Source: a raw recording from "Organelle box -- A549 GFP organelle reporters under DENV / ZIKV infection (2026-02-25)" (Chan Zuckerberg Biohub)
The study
Live A549 human lung adenocarcinoma cells, each well carrying one GFP-tagged organelle marker, were imaged in 3D every 6 h on a spinning-disk confocal in Dengue-infected, Zika-infected and two uninfected wells. The collection allows organelles to be compared across conditions; this field was not chosen for what it shows.

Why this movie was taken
It is one of nine Dengue fields (well C5) with this marker. Left: GFP-GOLGA2, a Golgi apparatus marker, as a maximum projection that may not span the whole cell depth (gamma 0.7, fixed contrast, reduced in size; brightest parts can saturate). Right: label-free phase reconstructed from brightfield, one plane. Only a minority of cells on this plate appear to carry the tag. No channel reports which cells are infected. There are four frames, at 0, 6, 12 and 18 h after the first; filming began a few hours after virus was added, dose not given. Scale 0.352 µm per pixel. Cells can move, divide or detach unseen between frames. No correction for bleaching, drift or focus was added. Fields of one well may overlap and are not independent replicates.

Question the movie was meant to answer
In a well given Dengue virus, do the GOLGA2 signal and the appearance of the cells change over 18 h, and if so how, compared with uninfected and Zika wells?

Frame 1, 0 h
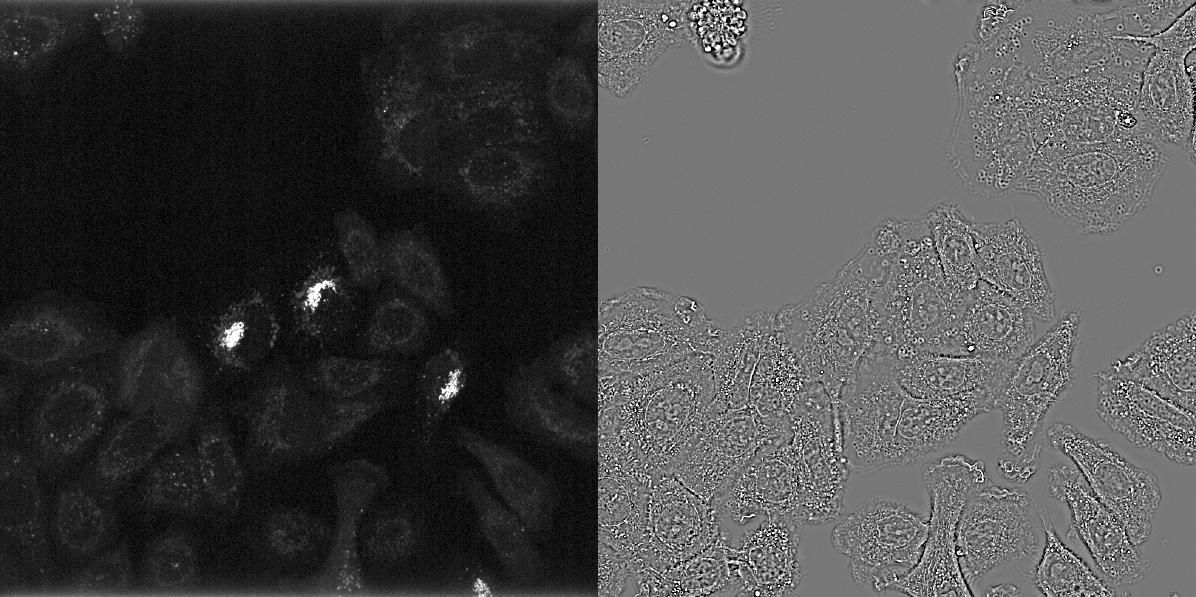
GOLGA2 (GM130) is a matrix protein on the cytoplasmic face of the cis-Golgi, where it helps tether vesicles arriving from the ER and link stacks into a ribbon. In interphase, dynein and microtubules normally gather that ribbon beside the nucleus, near the centrosome. From other work, dengue replicates on remodelled ER membranes, buds into the ER, and sends its particles through the Golgi, where furin cleaves prM in the trans-Golgi region. The experiment therefore asks whether infection disturbs an organelle the virus needs for its own export.

At this point the Golgi is assembled and polarized: three clearly tagged cells in the central patch each hold a dense, one-sided juxtanuclear cluster, and a fourth is cut off at the field's edge. Fainter puncta around the nucleus in these cells are probably outlying cis-Golgi elements or transport intermediates. Saturation hides structure within the clusters. The dim haze and specks in the other cells may be autofluorescence or weak tag, so their Golgi cannot be judged.

Most A549 cells are flat, spread and joined in epithelial islands with free edges to migrate into. One rounded, heavily blebbed cell is probably dying, but a single death does not implicate virus. Nothing here identifies infected cells, and this is already hours after inoculation, so it is not a pre-infection baseline.

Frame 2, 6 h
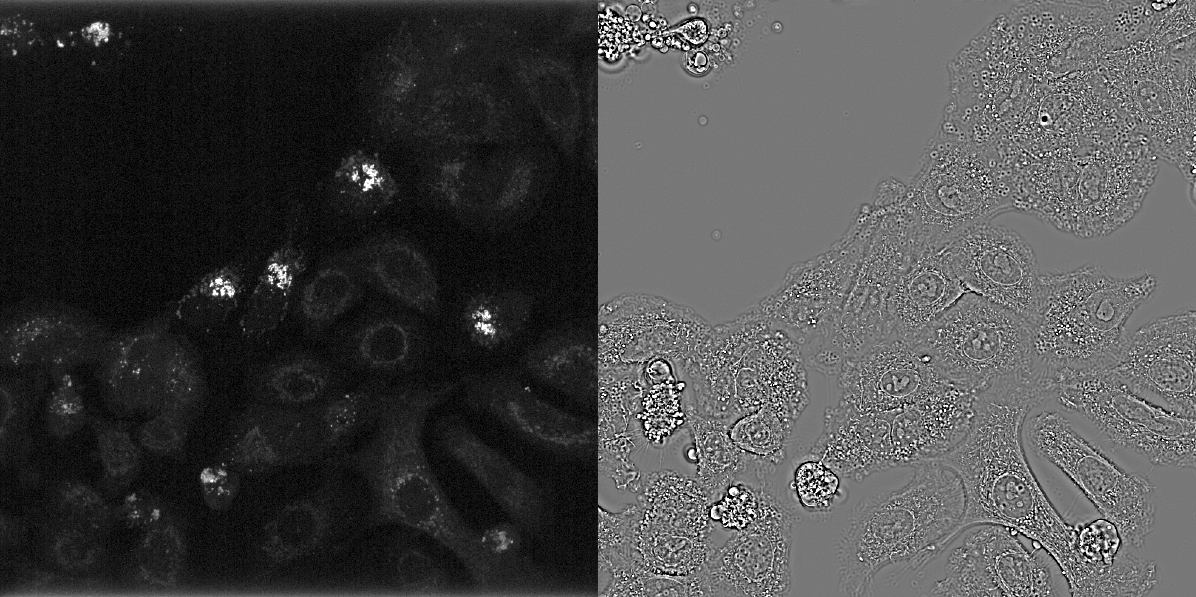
The Golgi stays gathered on one side of the nucleus in the strongly tagged cells, but its ribbon now looks less continuous. The dense bands seen at 0 h have become looser groups of coarse clumps, most clearly in the paired neighbours and the cell to their right, if these are the same cells: the largest connected piece holds about 50-80% of each cell's brightest GOLGA2 area, against about 80-95% before. Weaker ribbon linking or early fragmentation could do this, as could ordinary remodelling during migration, Golgi reassembly after an unseen division, or a change in focus or saturation.

The epithelium has migrated into its open space, so the two islands that were separate at 0 h now meet through a bridge of flat cells. A fourth tagged cell sits in that bridge; it probably migrated in or is a daughter, but six hours hides which.

Death has increased: four new rounded, granular cells now sit among flat, intact neighbours, and the blebbed cell's region holds debris. Their bright patches in the GFP channel may be autofluorescence or collapsed contents, so they should not be scored as Golgi. Virus-induced death is possible, but handling, light or normal turnover could contribute, and no signal here marks infection.

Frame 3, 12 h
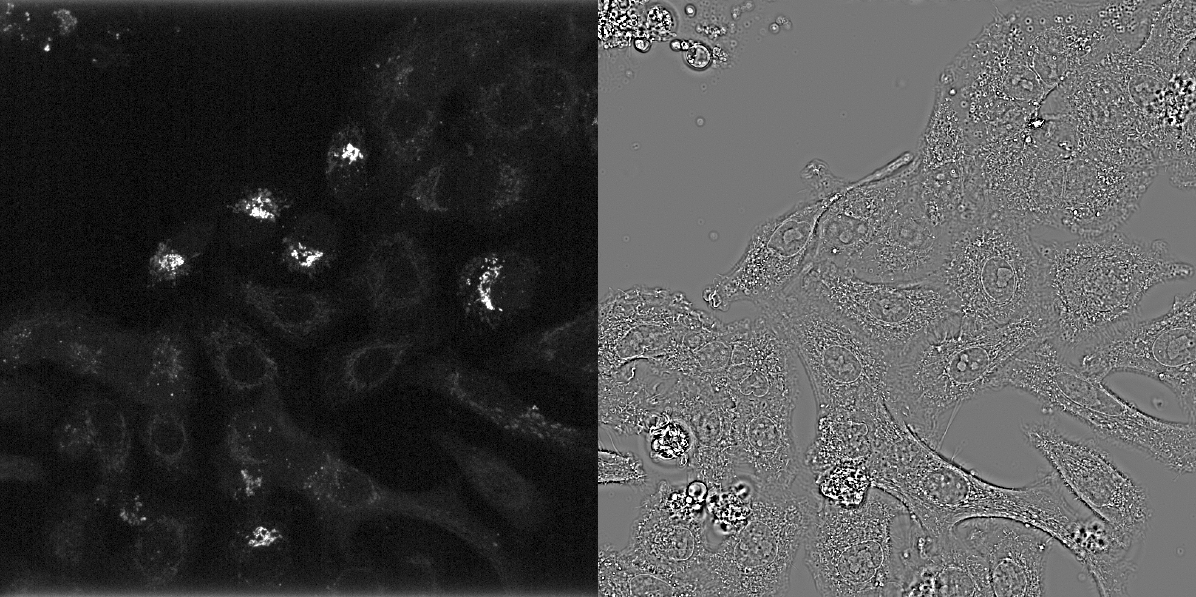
The Golgi has not continued to break down: in the strongly tagged cells, GOLGA2 is still gathered beside the nucleus, and some clusters look more connected than at 6 h. One cell in the central group now has a linked, branching band. The right-hand cell has spread its Golgi into a crescent about 20 µm long beside its nucleus, still in several pieces and with scattered elements outside it. This weakens progressive fragmentation as the reading of the 6 h clumps and favours ribbon remodelling, perhaps as cells spread or turn, though focus and saturation could contribute.

Five strongly tagged cells now occupy the central region instead of four, so one divided or migrated in unseen; a sixth, flat and intact, has appeared below them beside a granular corpse. The epithelium remains motile, with cells along the bridge elongated. One tagged bridge cell extends a long thin process while its Golgi lies on the opposite side of the nucleus, so the Golgi does not always face a cell's longest extension.

Death continues in scattered rounded, granular cells, including a newly visible one at the right edge. The corpse at upper left has lost the bright, blebbed body seen at 6 h, but its granular mass remains, partly out of view, so its weaker signal need not mean degradation. Most cells stay flat with intact nuclei, so no field-wide cytopathic effect is evident.

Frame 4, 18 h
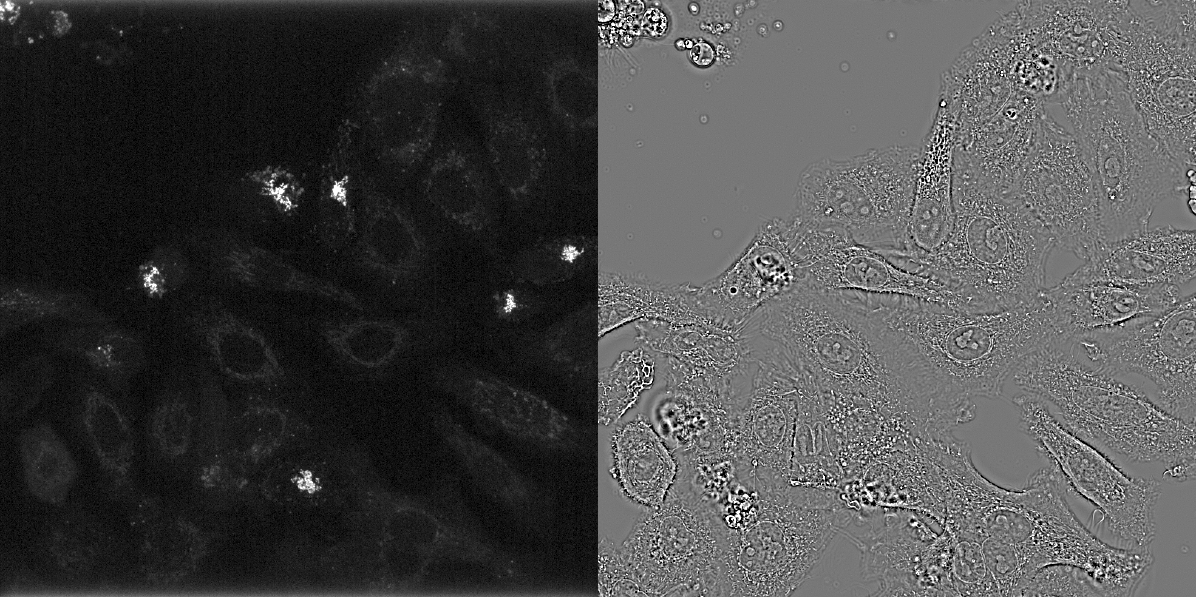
The Golgi remains assembled 18 h into filming: each strongly tagged cell still holds most of its GOLGA2 in one compact or branching cluster, and none has scattered it through the cytoplasm. In the elongated cell at the free edge, the cluster lies between the nucleus and the long process, the side it already occupied at 12 h if this is the same cell. Its spread neighbour has a branching ribbon.

The right-hand cell's long crescent is gone, and two adjacent, slimmer cells there now each carry a smaller, compact cluster. Division is the likely explanation: the two clusters cover about 25 and 16 µm², together close to the crescent's 39 µm², as expected if one Golgi was shared out. In mitosis generally, CDK1 phosphorylates GM130, which hinders vesicle tethering as the Golgi disassembles (PMC6754406), and each daughter rebuilds it. No mitosis was caught, so migration remains possible; the central group has one fewer tagged cluster, its fate unseen.

Granular, dying material persists. A new patch lies over or inside a tagged cell at the island's edge, across its nucleus, yet that cell stays spread with a compact Golgi. Gaps remain between cells at lower left, little changed in total area, while cells cover slightly more of the whole field. Most cells stay flat and intact. Without an infection marker, this neither shows a dengue effect on the Golgi nor excludes one.

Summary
GM130 (GOLGA2) marks the cis-Golgi, which interphase cells gather into a ribbon beside the nucleus using microtubules and dynein. At 0 h, three clearly tagged cells held dense, one-sided Golgi clusters. By 6 h these looked like looser groups of clumps. By 12 h several central clusters were more linked again, while the right-hand cell's Golgi had spread into a long, still broken crescent beside its nucleus. At 18 h every clearly tagged cell still had a gathered Golgi, compact or branching. The changes therefore look like remodelling rather than progressive breakdown, although 6 h gaps, saturation and uncertain cell identity limit that reading.

Meanwhile the epithelium migrated. Two islands separated by open space at 0 h were joined by a bridge of cells at 6 h, and bridge cells had elongated by 12 h. By 18 h the right-hand crescent had been replaced by two smaller clusters in adjacent cells, probably daughters. Rounded, granular dying cells increased from one obvious example at 0 h to about five sites at 6 h, and granular remains persisted through 18 h while most cells stayed flat and intact.

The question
Within this Dengue-well field, GOLGA2 changed in shape but not in basic organization: dense clusters at 0 h, looser clumps at 6 h, partly more connected ribbons at 12 h, and compact or branching clusters at 18 h, with no intact tagged cell dispersing its Golgi. Cell appearance changed more: death rose clearly between 0 and 6 h, and the survivors spread, elongated and joined the islands.

A small comparison was possible with two uninfected fields (one per well), two Zika fields and one further Dengue field. Tagged cells in both uninfected fields and in one Zika field also kept gathered Golgi, and an uninfected cell carried a similarly clumpy ribbon throughout, so the clumps here need no virus to explain them. The one clear dispersal was in an uninfected rounded cell, evidently in mitosis. The second Dengue field and the other Zika field had no strongly tagged intact cell to compare. Death differed more: granular corpses accumulated in all five virus-well fields except for a slight decline here after 6 h, counting this one, while neither uninfected field built them up and both showed rounded dividing cells instead. This fits virus-associated death, but the fields are few, this one already had a dying cell at 0 h, infected cells are unmarked, and wells may differ for other reasons. In other cell lines GM130 spread out 48 h after dengue or Zika infection (PMC8648732), later than this movie probably reaches, so a later Golgi effect is not excluded.

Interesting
1. The right-hand cell's long crescent (12 h, about 39 µm²) gives way to two compact Golgi in neighbouring cells (18 h, about 25 and 16 µm²). An enlarged pre-mitotic Golgi may have been partitioned between daughters. Confidence is moderate, because mitosis was unseen. Imaging every 10 minutes with a DNA marker would settle it, and infection could then be tested for slowing ribbon reassembly.

2. In the elongated free-edge cell at 18 h, the Golgi lies between the nucleus and the long process, but in a bridge cell at 12 h it lies on the opposite side from the process. Polarized secretion may support some extensions, while others may be trailing tails. Confidence is low from two cells. Tracking Golgi angle against migration direction in many cells, with and without virus, would test this.

3. Dark granular remains lie over or within the outlines of flat cells at 12 and 18 h, including one across the nucleus of a tagged cell whose Golgi stays compact. Neighbours may be engulfing corpses, which could also carry viral material into them. Confidence is low, since one phase plane cannot separate engulfed from overlying debris. Membrane and acidification dyes in 3D, an engulfment inhibitor and dengue antigen staining would distinguish these.

